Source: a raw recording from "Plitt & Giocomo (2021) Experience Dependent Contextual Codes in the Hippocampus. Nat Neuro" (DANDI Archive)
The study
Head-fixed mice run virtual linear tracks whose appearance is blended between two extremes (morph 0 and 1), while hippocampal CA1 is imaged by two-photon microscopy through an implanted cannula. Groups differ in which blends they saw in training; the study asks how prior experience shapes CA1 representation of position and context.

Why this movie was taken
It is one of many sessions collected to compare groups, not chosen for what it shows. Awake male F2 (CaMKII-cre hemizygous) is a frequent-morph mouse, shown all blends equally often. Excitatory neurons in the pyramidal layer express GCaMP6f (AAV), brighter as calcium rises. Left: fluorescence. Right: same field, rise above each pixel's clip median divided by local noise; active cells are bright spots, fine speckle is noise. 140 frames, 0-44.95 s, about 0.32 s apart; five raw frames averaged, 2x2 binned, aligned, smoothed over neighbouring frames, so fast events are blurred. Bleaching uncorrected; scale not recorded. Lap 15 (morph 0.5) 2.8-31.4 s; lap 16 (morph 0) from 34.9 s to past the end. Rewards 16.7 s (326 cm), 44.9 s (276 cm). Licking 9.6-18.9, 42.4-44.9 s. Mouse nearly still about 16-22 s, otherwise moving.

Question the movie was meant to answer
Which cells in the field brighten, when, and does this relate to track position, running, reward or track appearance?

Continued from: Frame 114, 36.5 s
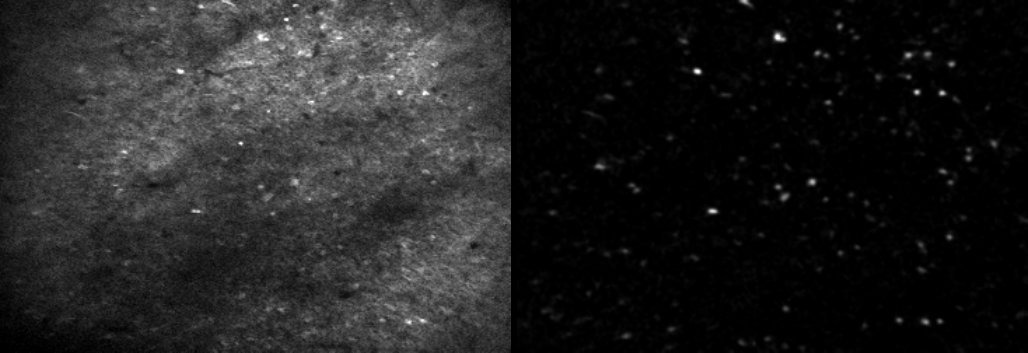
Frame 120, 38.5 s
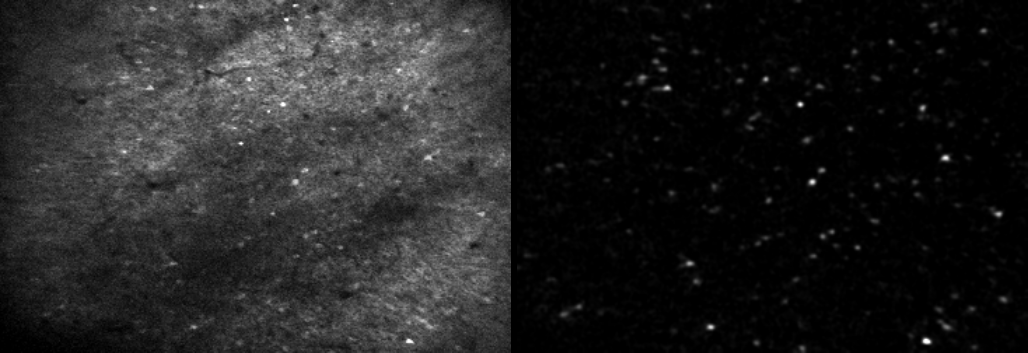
CA1 carries its sequence further along the morph 0 lap, with pyramidal cells holding their activity for different lengths of time. The upper central and upper-left somata that were bright at 36.5 s fade within about a second, as does the upper-right pair. The right-hand neighbour of the weakening central soma keeps strengthening and stays among the brightest from 36.9 s to 38.2 s, so it probably fires repeatedly. By contrast, an upper-right cell rises at 36.9 s, peaks around 37.2-37.5 s and is fading by 38.2 s, closer to one brief burst.

Others join at separate times: a far-right soma and one at the lower edge become bright by 37.5 s and persist, while an upper central cell is faint at 37.8 s and bright by 38.2 s. A small lower-right cluster peaks near 37.5-37.8 s, then fades.

The lower-edge soma was also strongly active over much the same stretch of lap 15, and the pattern as a whole resembles that stretch (correlation about 0.45). Many of the strongest cells differ, so the overlap is partial. Successive place fields fit this order, with the morph 0 scenery or lap-to-lap variation behind the differences; the mouse ran both stretches in nearly the same time, so elapsed time is not excluded.

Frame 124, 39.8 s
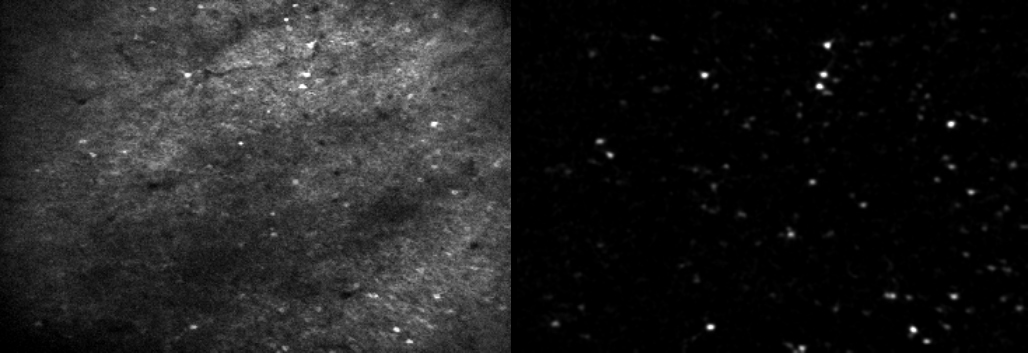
CA1 recruits another staggered set of pyramidal cells along the morph 0 lap, still over two seconds before licking begins. In an upper central column, the lowest soma rises at 38.8 s and stays very bright from 39.1 s, the one above follows at 39.5 s, and a third, higher still, goes from faint to very bright by 39.8 s. The upward order may be chance, since CA1 pyramidal cells have few direct connections with one another. Faint thin extensions appear as the lowest and highest of these somata brighten, probably dendrites filling with calcium during strong firing.

An upper-right cell holds full brightness from 39.1 s, whereas another below it peaks then and is weak by 39.8 s, so it probably fired only briefly. At the lower right edge, one soma fades as its neighbour takes over. The long-active central cell declines slowly.

The highest cell of the column lights near 150 cm, close to where it fired in lap 15, and a few others return at that place too, whereas the two lower cells of the column were not strongly active there. Successive place fields are the best fit, with some cells shared between the two appearances and others not; time is not excluded, because the mouse took similar times to reach this point.

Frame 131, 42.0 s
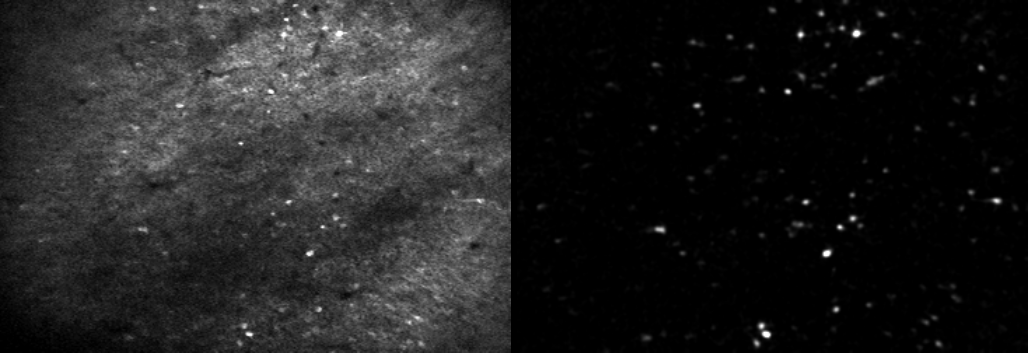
CA1 moves to yet another set of pyramidal cells as the mouse nears the point where licking will start (42.4 s). The upper central column goes silent from the bottom up: its lowest soma dims from 40.4 s and is weak by 41.4 s, the middle one follows, and the highest is still moderately bright at 41.4 s and weak only by 42.0 s. A cell touching the middle one brightens as that cell begins to fade, so the pair are probably separate neurons.

Replacements are staggered. A soma left of the column is bright by 40.4 s and still active at 42.0 s, a right-hand cell peaks near 40.1-40.7 s and then decays, and a lower central one climbs from faint at 40.1 s to among the brightest by 40.7 s. A lower-edge pair builds last. A thin line extends from a far-right soma as it brightens at 41.7-42.0 s, probably a neurite filling with calcium; an elongated streak growing in the upper layer may be another.

These cells precede both licking and reward in this lap, so neither triggers them. The lower central soma rises near 170 cm and the brighter lower-edge cell near 190-220 cm, close to where each rose in lap 15. In that lap licking had already begun when the lower-edge cell fired, so these cells follow place, or time since the lap began, more closely than licking or track appearance.

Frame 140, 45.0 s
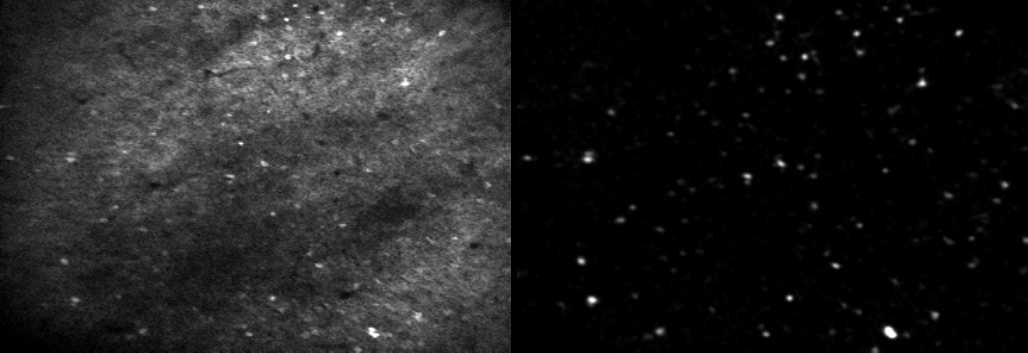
CA1 keeps handing activity between pyramidal cells as the mouse licks from 42.4 s and approaches the reward, with no field-wide burst when licking begins. The soma left of the silent upper column fades by 42.7 s, followed by the lower central cell and, more slowly, the lower-edge pair. A mid-left cell peaks around 42.7 s, a lower-left one around 43.0-43.3 s, and a central cell near 43.3-44.0 s before dimming. A lower-right soma climbs from 43.0 s and stays very bright to the end, probably through sustained firing, while two more cells on the left strengthen by 44.6 s, along with one at upper right.

All these rises precede reward at 44.9 s, so delivery cannot cause them, and the last frame is too early to show a response. Turnover during licking again argues against a shared lick signal. The resemblance to lap 15, present up to about 220 cm, fades here: over 240-276 cm few of the same cells return, although the mouse moved at a similar speed there. The two track appearances may be represented differently near the reward, or the cells may be tied to the reward, which comes 50 cm earlier in this lap; lap-to-lap variability is also possible. Many laps would be needed to tell.

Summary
CA1 pyramidal cells share the representation of an experience by firing in turn: inputs drive a few at a time while inhibition probably keeps the rest quiet. GCaMP6f reports each burst as a bright soma that fades as calcium is cleared. While the mouse moved, a sparse active set turned over within one to two seconds, with brief and sustained responders intermingled.

This exchange crossed the start of lap 15 (2.8 s) and continued as licking began (9.6 s). Around reward (16.7 s), with the mouse nearly still, a more clustered group brightened by 16.8-17.5 s and mostly faded by 18.8 s, and a largely different set followed at 19.1-19.7 s. That set then changed little and dwindled to about a dozen cells at 22.6-23.9 s, while the mouse stayed at 326 cm. About 40 were active at 25.2 s, as it moved off. Staggered turnover returned, crossed the end of lap 15 (31.4 s) and the start of lap 16 (34.9 s), and continued until reward at 44.9 s, where the movie ends. From about 32 s it partly repeated the sequence of the first 11 s.

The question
Partly answered. The movie shows clearly which cells brighten and when: 0.0, 8.4, 19.7, 35.2 and 45.0 s share no strongly active somata. It also shows that much of the order is reproducible. Activity in the two gaps before laps matches with a correlation of 0.6-0.7, and at matched positions laps 15 and 16 match at 0.3-0.7 up to about 240 cm, against about zero at other positions. Turnover slows when the mouse stops. Together these favour position or distance travelled, including between laps, over spontaneous firing or a clock; speed was too similar in the two laps to exclude elapsed time. Lick onset (9.6, 42.4 s) brought no field-wide burst. The 16.8-17.5 s group follows one reward, but stopping coincides with it.

For track appearance, the shared sequence means morph 0.5 and morph 0 were not represented by wholly separate cell sets on these two laps. The match falls to about 0.1 beyond 240 cm, but one pair of laps cannot say why. The same comparison in a clip from a rare-morph mouse separates tracks: its morph 0.5 lap matches its morph 1 lap and not its morph 0 lap beyond the first stretch. In another clip from this mouse, two morph 1 laps barely match, so a poor match alone does not prove an effect of appearance.

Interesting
First, the sequence recurs on a differently blended track, then diverges near the reward. I am sure of the recurrence, unsure of the cause of the divergence. In other work some CA1 cells shift their fields with the reward (PMC12229899), and here reward came at 326 and 276 cm. Many laps with reward and morph varied independently would separate these.

Second, about a quarter of the strong cells at 24.6-25.5 s, as the mouse left 326 cm, had also lit around reward at 17.1-17.8 s. Reward alone does not explain them; place, or the change between stopping and moving, could. This happened once. Omitting reward during matched stops, with ripple recordings, would test it.

Third, activity sank to about a dozen cells in stillness and rose with movement. Active counts also fall around stops in clips from another session and another mouse, so movement state probably sets how many cells fire. Imposing stops elsewhere on the track would separate this from sparse coding of the reward site.

Fourth, a few somata stay bright in the raw fluorescence from 0.0 to 45.0 s yet rarely stand out above their medians. They may overexpress the indicator, be unhealthy, or fire persistently; the cause is a guess, and histology for nuclear GCaMP would help.

